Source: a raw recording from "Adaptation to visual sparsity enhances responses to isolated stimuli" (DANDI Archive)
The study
The authors image genetically targeted neurons of the motion-vision pathways in the optic lobe of living, head-fixed Drosophila while the fly views light and dark patterns. They ask whether and how these neurons adapt to stimulus sparsity, that is, whether contrast changes are rare and isolated or dense. The optic lobe is built of repeating columns serving neighbouring points of the visual field, and splits signals into ON (brightening) and OFF (darkening) pathways.

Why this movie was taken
It is one of many recordings across cell types, not chosen for what it shows, and may be uneventful. Mi1 neurons (ON-pathway medulla cells) of a female, 2-7 days old (w-; GACh3.0; R19F01), express GRAB-ACh3.0, brighter when extracellular acetylcholine at the cells is higher. One two-photon plane, 930 nm excitation. Top: fluorescence. Bottom: change from each pixel's clip median (grey none, white brighter, black dimmer). First minute (0 to 59.62 s, 156 frames) of a 15 min recording; 5 raw frames averaged per frame, about 0.38 s apart at the stated 13 frames/s (the file also gives 3). Background subtracted, smoothed, fixed contrast; no bleaching correction. Stimuli and their times are not recorded, nor is the scale. Speckle is photon noise; paired black and white edges may be tissue motion, faint stripes stray light.

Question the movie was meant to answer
Does the acetylcholine signal at Mi1 cells change during the visual stimulation session, and if so when, where and in which direction?

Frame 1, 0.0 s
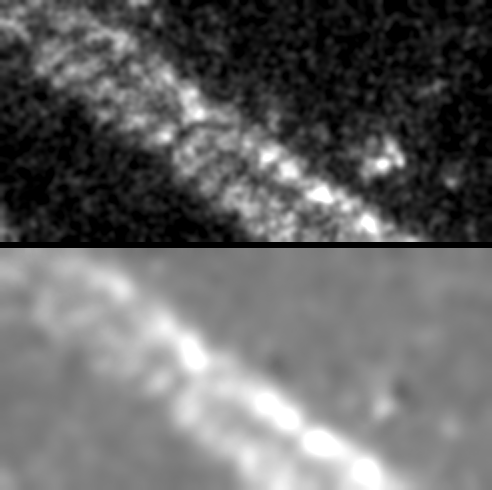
Mi1 neurons are columnar ON-pathway cells of the medulla, one per column, so a single plane cuts through many neighbouring arbors that together form a layered band. In other work, the lamina cell L1 contacts Mi1 through inhibitory glutamate synapses, so its hyperpolarization to light releases Mi1 and gives an ON response, while cholinergic L3 also contacts Mi1 [PMC8967382]. Mi1 is itself cholinergic and contacts the T4 motion detectors, most likely exciting them [PMC5435463]. GRAB-ACh on the Mi1 membrane therefore reports acetylcholine outside the cell, whether Mi1 or its neighbours released it. The experiment asks how this signal follows contrast changes and whether it adapts when they become dense or rare.

Here the Mi1 arbors run as a continuous oblique band, with a row of bright, bead-like varicosities along one margin and finer, dimmer neurite mesh along the other; these are probably different sublayers or arbor parts, though the layer cannot be identified from this plane. Nearly the whole band sits above its clip median, most strongly at the beads, while surrounding neuropil stays near zero. Acetylcholine may thus be high as recording begins, perhaps after stimulus or laser onset. Uncorrected bleaching would also make early frames brightest where sensor is densest, so the speed of decline, and any recovery, must decide. The separate small patch shows paired light and dark edges, suggesting slight tissue displacement.

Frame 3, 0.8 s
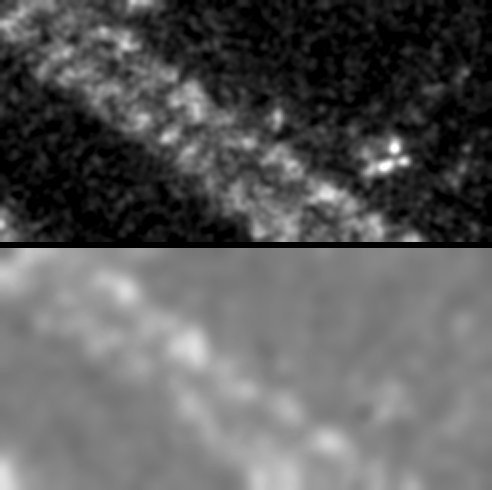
Acetylcholine around the Mi1 arbors falls by about half within 0.8 s, probably as release drops and acetylcholinesterase clears the transmitter. The bead-rich sublayer loses most, but not in step: the middle varicosities dim by 0.4 s, while one farther along stays strong and fades only by 0.8 s. The finer neurites on the opposite margin dim less, apart from a spot that brightens at 0.4 s and then weakens. Such staggering would fit columns losing release at slightly different times, though the stimulus is unknown.

Bleaching alone is unlikely, because the separate patch keeps its brightness while the band dims. The tissue does shift sideways slightly here and the patch sharpens into distinct puncta, so movement may alter single beads, but it cannot easily halve the whole band. In the other Mi1 flies recorded for this study the signal also begins high and falls over the first seconds, so the cause is something shared at the start of a recording, such as a change in light level or the laser turning on. The band is still mostly above its median, so the decline is incomplete.

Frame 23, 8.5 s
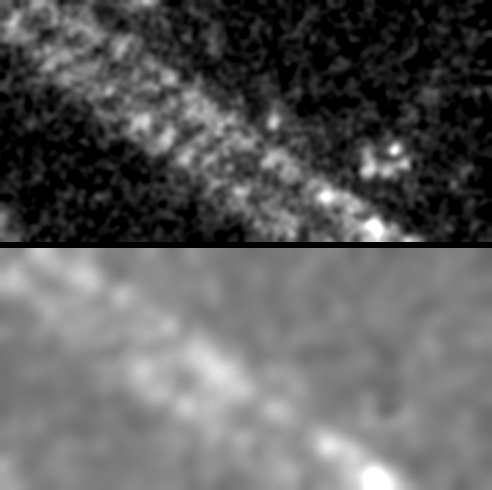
Acetylcholine around the Mi1 arbors now surges across the whole band in a regular beat, as full-field stimulation would cause. After the band reaches its median by 1.9 s, it brightens almost everywhere at 4.2 s, again at 6.2 s and again at 8.1 s, about 2 s apart. Each rise is complete within about 0.4 s and decays over roughly a second; the weaker mid-band signal at 4.6 s is the tail of the first. The columns near the far end begin to rise at 5.8 s, just ahead of the second surge. At 8.5 s the third is already fading in mid-band, while a varicosity cluster at the far end of the bead row is still at its strongest.

Movement is a poor explanation: the band shifts no more during surges than between them, and the separate patch keeps its overall brightness. Other Mi1 flies recorded for this study surge at 4.2 s and then near 6 and 8 s, which points to a shared visual stimulus. In an L3 recording from another fly, calcium in these OFF-responding cells falls at each of these moments. If the timing was shared, the light was brightening, and ON cells such as Mi1 itself are likelier sources of this acetylcholine than L3.

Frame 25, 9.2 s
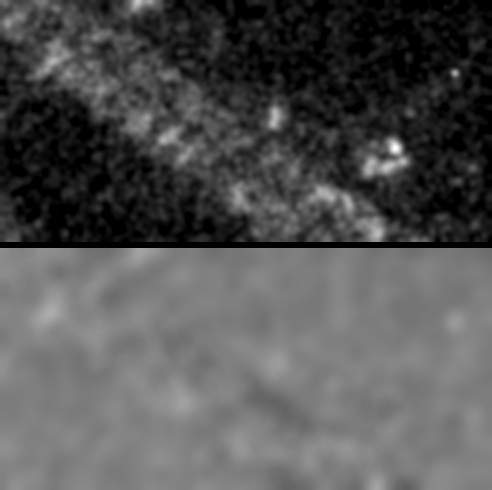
The Mi1 band loses its third surge over about a second, mid-band columns first. The mid-row varicosities are back at their median by 8.8 s, the finer neurites still hold a little signal then, and the far-end varicosity cluster keeps more than a third of its rise and only falls by 9.2 s. Such a graded decline is what release stopping and acetylcholinesterase clearing the transmitter should give.

The late fall at the far end probably reflects columns that respond later or release for longer, because the same varicosities also outlasted mid-band after the surges at 4.2 and 6.2 s. The tissue does shift slightly: the far-end spots reshape into an arch and the separate patch dims a little at 8.8 s before recovering. This could distort individual beads, but it does not account for a surge that recurs every 2 s across the whole band.

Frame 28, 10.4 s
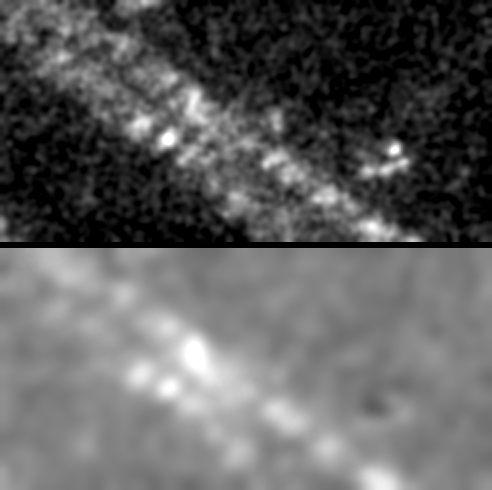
The Mi1 band brightens again, almost all at once, about 2 s after the previous surge and so on the same beat. It stays near or slightly below its median at 9.6 s, and by 10.0 s only mid-band shows a faint rise. By 10.4 s varicosities stand out along both margins, most strongly one mid-way along the bead row, with two sharp spots opposite it among the finer neurites. Release of acetylcholine onto many columns at once, driven by a repeating full-field brightening, explains this best.

The far-end arch becomes a straight row of compact beads, and the separate patch dims in part on its side facing the band. Some of this is slight tissue displacement and may exaggerate single beads. It does not explain the surge, since the patch kept or gained brightness on that side in the surges at 4.2, 6.2 and 8.1 s.

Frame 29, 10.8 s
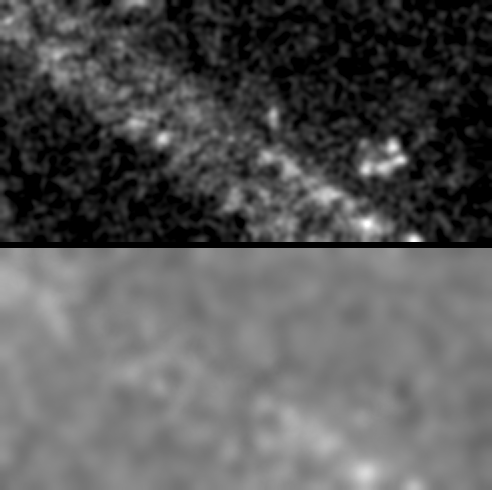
The Mi1 band loses more than half of its rise within 0.4 s and the rest over the next 0.4 s, as clearance after a short burst of release would predict. Mid-band clears fastest: the varicosity that was brightest blends into the mesh at its median, and the two spots among the finer neurites remain visible but near their usual level.

The far-end varicosities stay clearly raised and are the last to settle, as after each earlier surge. That repeated order suggests a real difference between columns, with later or longer release toward that end. Incomplete return of tilted tissue is a weaker alternative, since the band shifts sideways no more during surges than between them. The separate patch regains its side facing the band, but its brightness has not followed the surges consistently, so it gives little support for a depth shift as their cause.

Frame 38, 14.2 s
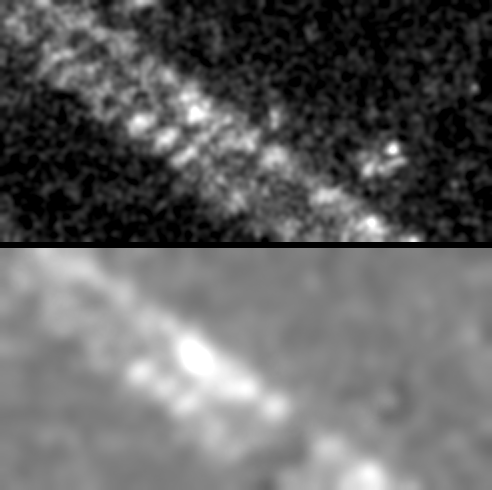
Acetylcholine release around the Mi1 arbors keeps its beat, with surges at 12.3 and 14.2 s. The band is near its median at 11.5 and 11.9 s, brightens mainly along the bead row at 12.3 s, is back at its median by 13.1 s, then surges more strongly at 14.2 s. The mid-row varicosities are strongest both times, while the finer-neurite margin joins clearly only at 14.2 s.

Six surges, from 4.2 to 14.2 s, have now come about 2.0 s apart, and the other Mi1 flies keep nearly the same times, as a shared visual stimulus would require and rhythmic movement of one fly would not. The separate patch varies a little, but not in step with the surges. Their size varies without a steady decline, so this short train gives no clear sign of adaptation. The round 2 s interval also suits the stated 13 frames/s better than the file's alternative of 3, although it does not prove it.

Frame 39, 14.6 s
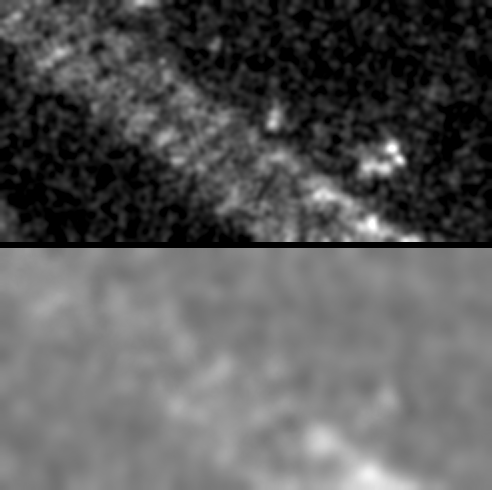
The Mi1 arbors lose more than half of this surge within 0.4 s, while the far-end varicosities keep almost all of theirs, as after every earlier surge. The mid-row varicosity, strongest at 14.2 s, sinks into the mesh near its median. Release has probably stopped and clearance is fast in mid-band, while the far-end columns still receive acetylcholine or respond later.

Mi1 columns map visual space, so a stimulus that reaches part of the eye slightly later could produce such a lag, as could real differences in clearance; this is a guess without stimulus records. Several beads on both margins keep their positions as they dim, so a large sideways shift is unlikely. The separate patch sharpens a little as the band falls, but patch changes have not accompanied the surges reliably, and a beat shared with other flies leaves movement a minor contributor.

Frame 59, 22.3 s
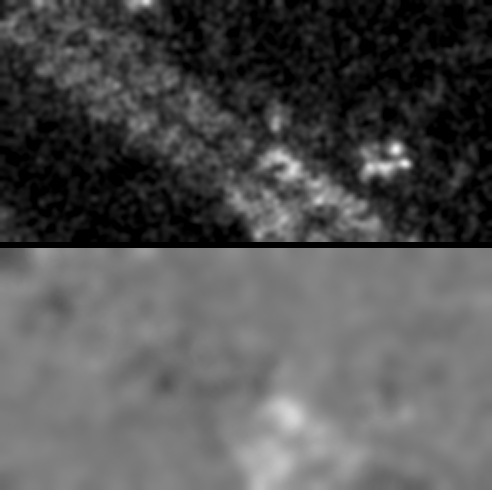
Acetylcholine around the Mi1 arbors surges across the band once more at 16.2 to 16.5 s, the seventh surge at about 2 s intervals, and then the beat stops. Other Mi1 flies recorded for this study also stop here, so the stimulus probably changed. The band is at its median from 17.3 to 19.2 s.

Mi1 arbors in one short stretch, beside the far-end varicosities, then gain signal while the rest of the band does not, a pattern suited to local release. The rise begins at 19.6 s and is already strong by 20.4 s. It holds through 22.3 s and crosses from one margin to the other, as expected if a few neighbouring columns were active through their depth, perhaps driven by a local patch of the stimulus. The separate patch keeps its main puncta, so an abrupt shift is unlikely. Slow drift in depth is not excluded: an arch replaces the compact far-end beads, a mid-band bead falls below its median, and the isolated spot beside the band softens.

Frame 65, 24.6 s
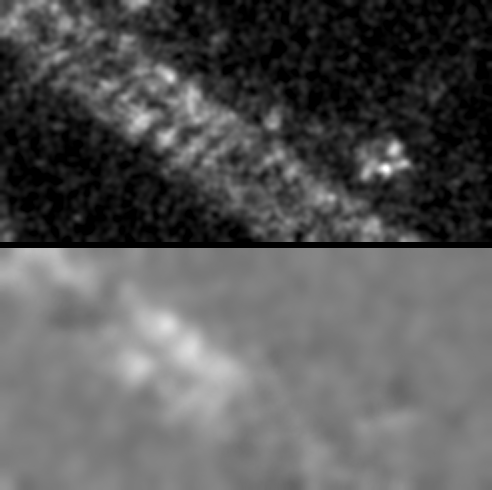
Acetylcholine around the Mi1 arbors now seems to rise and fall in different groups of columns at different times, which favours local release over one brain-wide cause. The far-end stretch peaks at 22.7 s, weakens at 23.1 s and is near its median by 23.5 s. This fall over about 0.8 s makes the slow depth drift I considered at 22.3 s less likely. The opposite end of the band is already brightening at 23.5 s. The rise then reaches the mid-band bead row at 24.2 s and spreads to the finer-neurite margin by 24.6 s, while the far end stays near its median.

Because Mi1 columns map visual space, cholinergic inputs or Mi1 itself may be following contrast at successive places, but this is a guess without stimulus times. The separate patch largely keeps its form. Its puncta still shift slightly in strength and the isolated spot beside the band fades briefly at 23.8 s, so some tissue movement, perhaps a tilt, remains possible.

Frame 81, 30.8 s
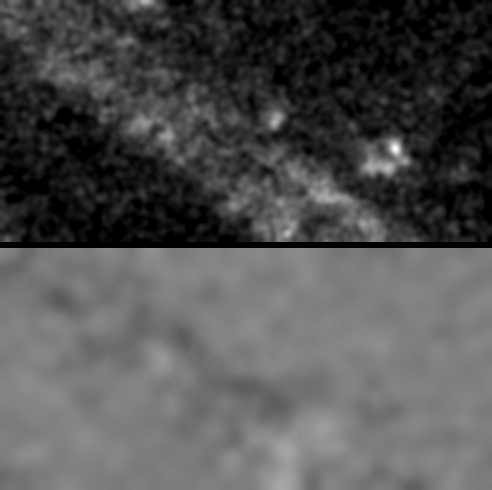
Acetylcholine around the Mi1 arbors continues to rise in separate groups of columns, and local release explains this better than movement of the whole brain. The first mid-band rise persists through 25.8 s and collapses by 26.2 s. A second one follows at 26.5 to 26.9 s, slightly nearer the far end and strong on both margins. Activity then moves to the opposite end, brightest at 27.7 s, leaves weaker mid-band signal at 28.1 to 28.5 s, and reaches the stretch beside the far end at 29.2 s, fading by 30.0 s. Such margin-to-margin patches suit neighbouring columns sharing input.

In the four other Mi1 flies a rise crosses part or all of the band between 26.5 and 28.1 s, as a moving edge would cause. This fly's jumps between column groups do not form one steady advance, perhaps because this plane samples the map unevenly; that is a guess. The separate patch keeps its main puncta while the band peaks. It shows paired edges at 28.8 s, when the band is nearly quiet, so a small sideways shift alone does not produce a surge. The faint far-end signal at 30.8 s is less certain: the arch returns and parts of the bead row fall below median, as slight depth drift could cause.

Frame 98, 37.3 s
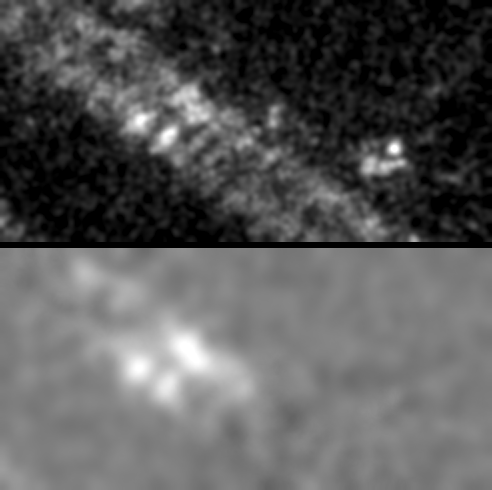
Acetylcholine around the Mi1 arbors rises in one group of mid-band columns after several quiet seconds, a clear case of local release. The band stays near or slightly below its median from 31.9 to 35.0 s. A faint rise appears in the mid-row varicosities of the bead row at 35.8 s and continues at 36.2 s. By 37.3 s that site is strong, two varicosities directly opposite among the finer neurites have joined it, and a weaker rise extends away from the far end, which stays near its median.

The separate patch barely changes, and the isolated spot keeps its form from 34.2 s on, so a depth shift is a poor explanation. Paired activity on both margins suits a few columns sharing input, probably local contrast. The bead row leads the finer neurites here, so acetylcholine may be released first in that sublayer, although the brighter beads could also simply make a small rise easier to see. The weak far-end rise at 30.8 s vanished along with the arch and was probably drift.

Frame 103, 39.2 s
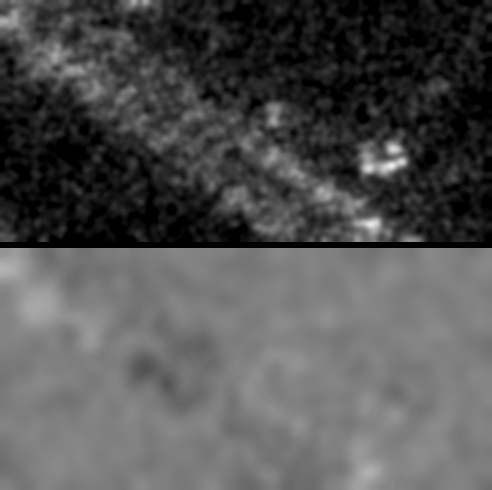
Acetylcholine around the Mi1 arbors falls in the mid-band columns while it rises at both ends, so separate column groups are again active at different times. The mid-band rise bridges both margins and widens slightly toward the far end at 37.7 s, is still strong at 38.1 s, then drops sharply by 38.5 s. At that moment the opposite end brightens from margin to margin, and the far-end varicosities, already rising at 38.1 s, reach their peak. Both ends fade over the next 0.8 s, leaving weak traces. Alone, this outward, two-ended order would suit contrast changing at separate points in the visual field. In the other Mi1 flies, however, peaks shift along the band between about 37.3 and 39.2 s, so a moving edge crossing columns that this plane samples unevenly is also plausible.

The separate patch keeps its puncta through this switch, which argues against movement. By 39.2 s the formerly active mid-band varicosities lie below their median. Acetylcholine may have dipped below its resting level there, but the patch's brightest punctum also dims and the far-end mesh reshapes, so depth drift could explain it.

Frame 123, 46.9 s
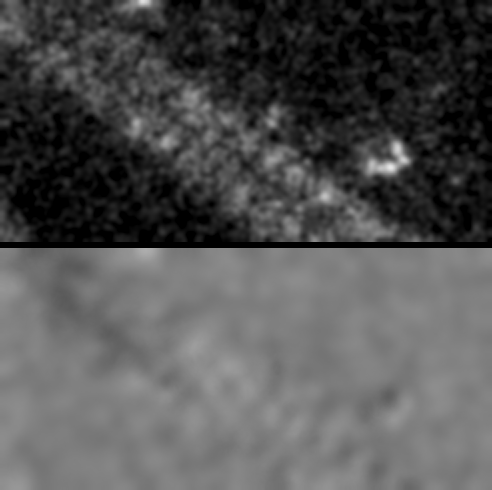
Acetylcholine around the Mi1 arbors is low at first and then rises again in a brief, staggered event. A weak mid-band rise at 40.8 to 41.5 s fades, and much of the band lies below its median from 42.7 to 43.8 s. Columns beside the far end brighten at 44.2 s and mid-band at 44.6 s. At 45.4 s the opposite end and mid-band rise clearly through their depth, and the far-end varicosities follow strongly at 46.2 s. By 46.9 s the band is near its median, with the opposite end below it. Other Mi1 flies recorded for this study also respond between 45.4 and 46.9 s, so a visual stimulus is the likely trigger.

The dip at 43 s may be a pause in release leaving acetylcholine below a median that includes active moments, with gradual bleaching lowering the floor. Bleaching alone would not allow the recovery at 45.4 s. Movement is harder to dismiss here than at 37.3 s: the separate patch changes outline, loses part of its side facing the band at 45.4 s and shows paired edges by 46.9 s. It may therefore distort the sizes, but it cannot explain timing shared with other flies.

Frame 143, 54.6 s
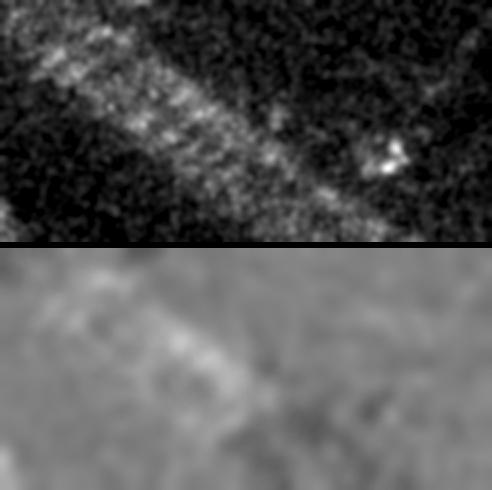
Acetylcholine around the Mi1 arbors stays low for several seconds, then rises across many columns over about 0.8 s. From 48.1 to 53.5 s, much of the band's half away from the separate patch lies below its median, with only brief, weak local rises: near the patch at 50.0 to 50.8 s, and at one site between mid-band and the patch end at 52.7 s. Signal begins to return at 53.8 s. By 54.6 s the columns from the opposite end to mid-band have brightened across much of their depth, most strongly along the margin facing the patch, while the stretch nearest the patch falls below median. Bleaching probably lowers the quiet baseline, since the separate patch is dimmer than at the start too, but it cannot produce this rise.

The opposite changes in the two halves suit columns receiving different contrast, though tissue tilt could mimic them. The patch loses part of its side facing the band, the isolated spot blurs, and structures at two field edges change in opposite directions. Movement therefore probably contributes, making this surge weaker evidence for release than the 37–39 s sequence.

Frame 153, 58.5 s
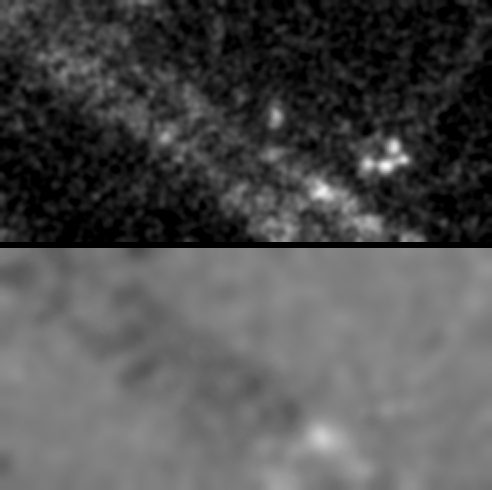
Acetylcholine around the Mi1 arbors peaks in mid-band and then moves to the columns nearest the separate patch. The rise that was building at 54.6 s narrows and strengthens at 55.0 s, centred on mid-row varicosities, and is weaker by 55.4 s, as the far-end varicosities brighten. These stay raised at 55.8 s but are below median by 56.5 s, when the opposite end rises weakly. The other Mi1 flies recorded for this study also respond between 54.2 and 56.9 s, so a visual stimulus is likely, perhaps an edge crossing neighbouring columns. Most of the band is at or below its median at 57.3 and 57.7 s.

From 58.1 s the columns near the patch brighten again, and at 58.5 s one varicosity leads while the rest of the band stays low. The patch regains its missing side by 57.3 s and keeps its puncta, so local release fits this small rise, although the isolated spot sharpens and a slight focus change may add to it. The low mid-band is probably largely bleaching: its quiet level and that of the patch have both fallen by roughly a tenth since the start.

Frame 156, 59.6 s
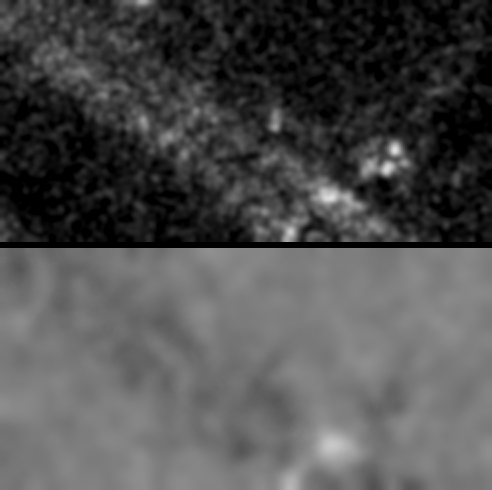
Acetylcholine around the Mi1 columns nearest the separate patch appears to fall and then rise again, while the rest of the band stays at or slightly below its median. The leading varicosity weakens by 58.9 s and is near its median by 59.2 s, a stepwise decline that suits release stopping and the transmitter being cleared. The second rise is complete within one averaged frame, at 59.6 s. It is strongest along the margin facing the patch, slightly farther toward the band's near end than before, with one spot on the opposite margin.

This repeat could be renewed cholinergic input to the same few columns, but movement probably contributes: tissue between the two bright sites drops below its median, the patch partly dims as its puncta change, and the isolated spot narrows. That weakens my preference for local release at 58.5 s. The minute ends with brief local fluctuations and a low mid-band, which bleaching may partly explain.

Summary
Mi1 neurons repeat column by column across the medulla and carry ON signals to T4 motion detectors. GRAB-ACh on their membranes reports acetylcholine released nearby, by Mi1 itself or by cholinergic neighbours.

The band began high at 0.0 s, strongest in the bead-like varicosities, and fell to its median by 1.9 s. Seven surges across the band followed at 4.2, 6.2, 8.1, 10.4, 12.3, 14.2 and 16.2–16.5 s, about 2.0 s apart. Each rose mostly within about 0.4 s and decayed over roughly a second, latest in the varicosities at the patch end. The beat then stopped and rises became local: the columns near the patch at 19.6–22.7 s, the opposite end and then mid-band at 23.5–25.8 s, mid-band again at 26.5–26.9 s, the opposite end at 27.3–27.7 s, the patch side at 29.2 s, mid-band at 36.5–38.1 s, then both ends at 38.5 s. Later events came at 44.2–46.2 s (peaking at 45.4 s, then at the patch end) and 53.8–55.8 s (mid-band at 55.0 s, then the patch end), with small local rises at 58.5 and 59.6 s.

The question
Largely answered: yes, the signal changes repeatedly, first across the whole band and then in separate column groups. A visual cause is likely though not recorded, because four other Mi1 flies surge at nearly the same moments between 4.2 and 16.9 s and respond again near 27, 38.5, 45.4–46.9 and 54–57 s. Tissue displacement does not follow the surges and the separate patch keeps its brightness through them, so movement is at most a minor contributor; it is most suspect around 45 and 54–55 s, when the patch loses part of its outline. The quiet level falls by about 11% over the minute and the patch by about 12%, so the low late baseline is probably mostly bleaching. Brief dips below median are small and uncertain. The surges vary in size without a steady decline, so one minute without stimulus identities cannot show adaptation to sparsity.

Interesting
In an L3 recording from another fly, calcium in these OFF-responding cells falls at each of the seven surge times. If the timing was shared, the surges mark brightening, and the acetylcholine comes from ON cells such as Mi1 itself rather than from L3. Confidence is moderate. Silencing Mi1 release while imaging the same sensor would test the source.

In the other Mi1 flies the event near 27 s and several later ones advance along the band, as moving edges would cause; here they jump between column groups. This plane may sample the visual map unevenly. Confidence is low; mapping receptive fields along the band with small flashes would test it.

Both margins of the band often rise together over a short stretch (22.3, 27.7, 37.3 s), with the bead row leading at 35.8–36.2 s. Neighbouring columns may release through their depth, or transmitter may spread between sublayers. I am moderately confident of the pattern, not of its cause. An acetylcholine-insensitive sensor and faster imaging at each margin would help.

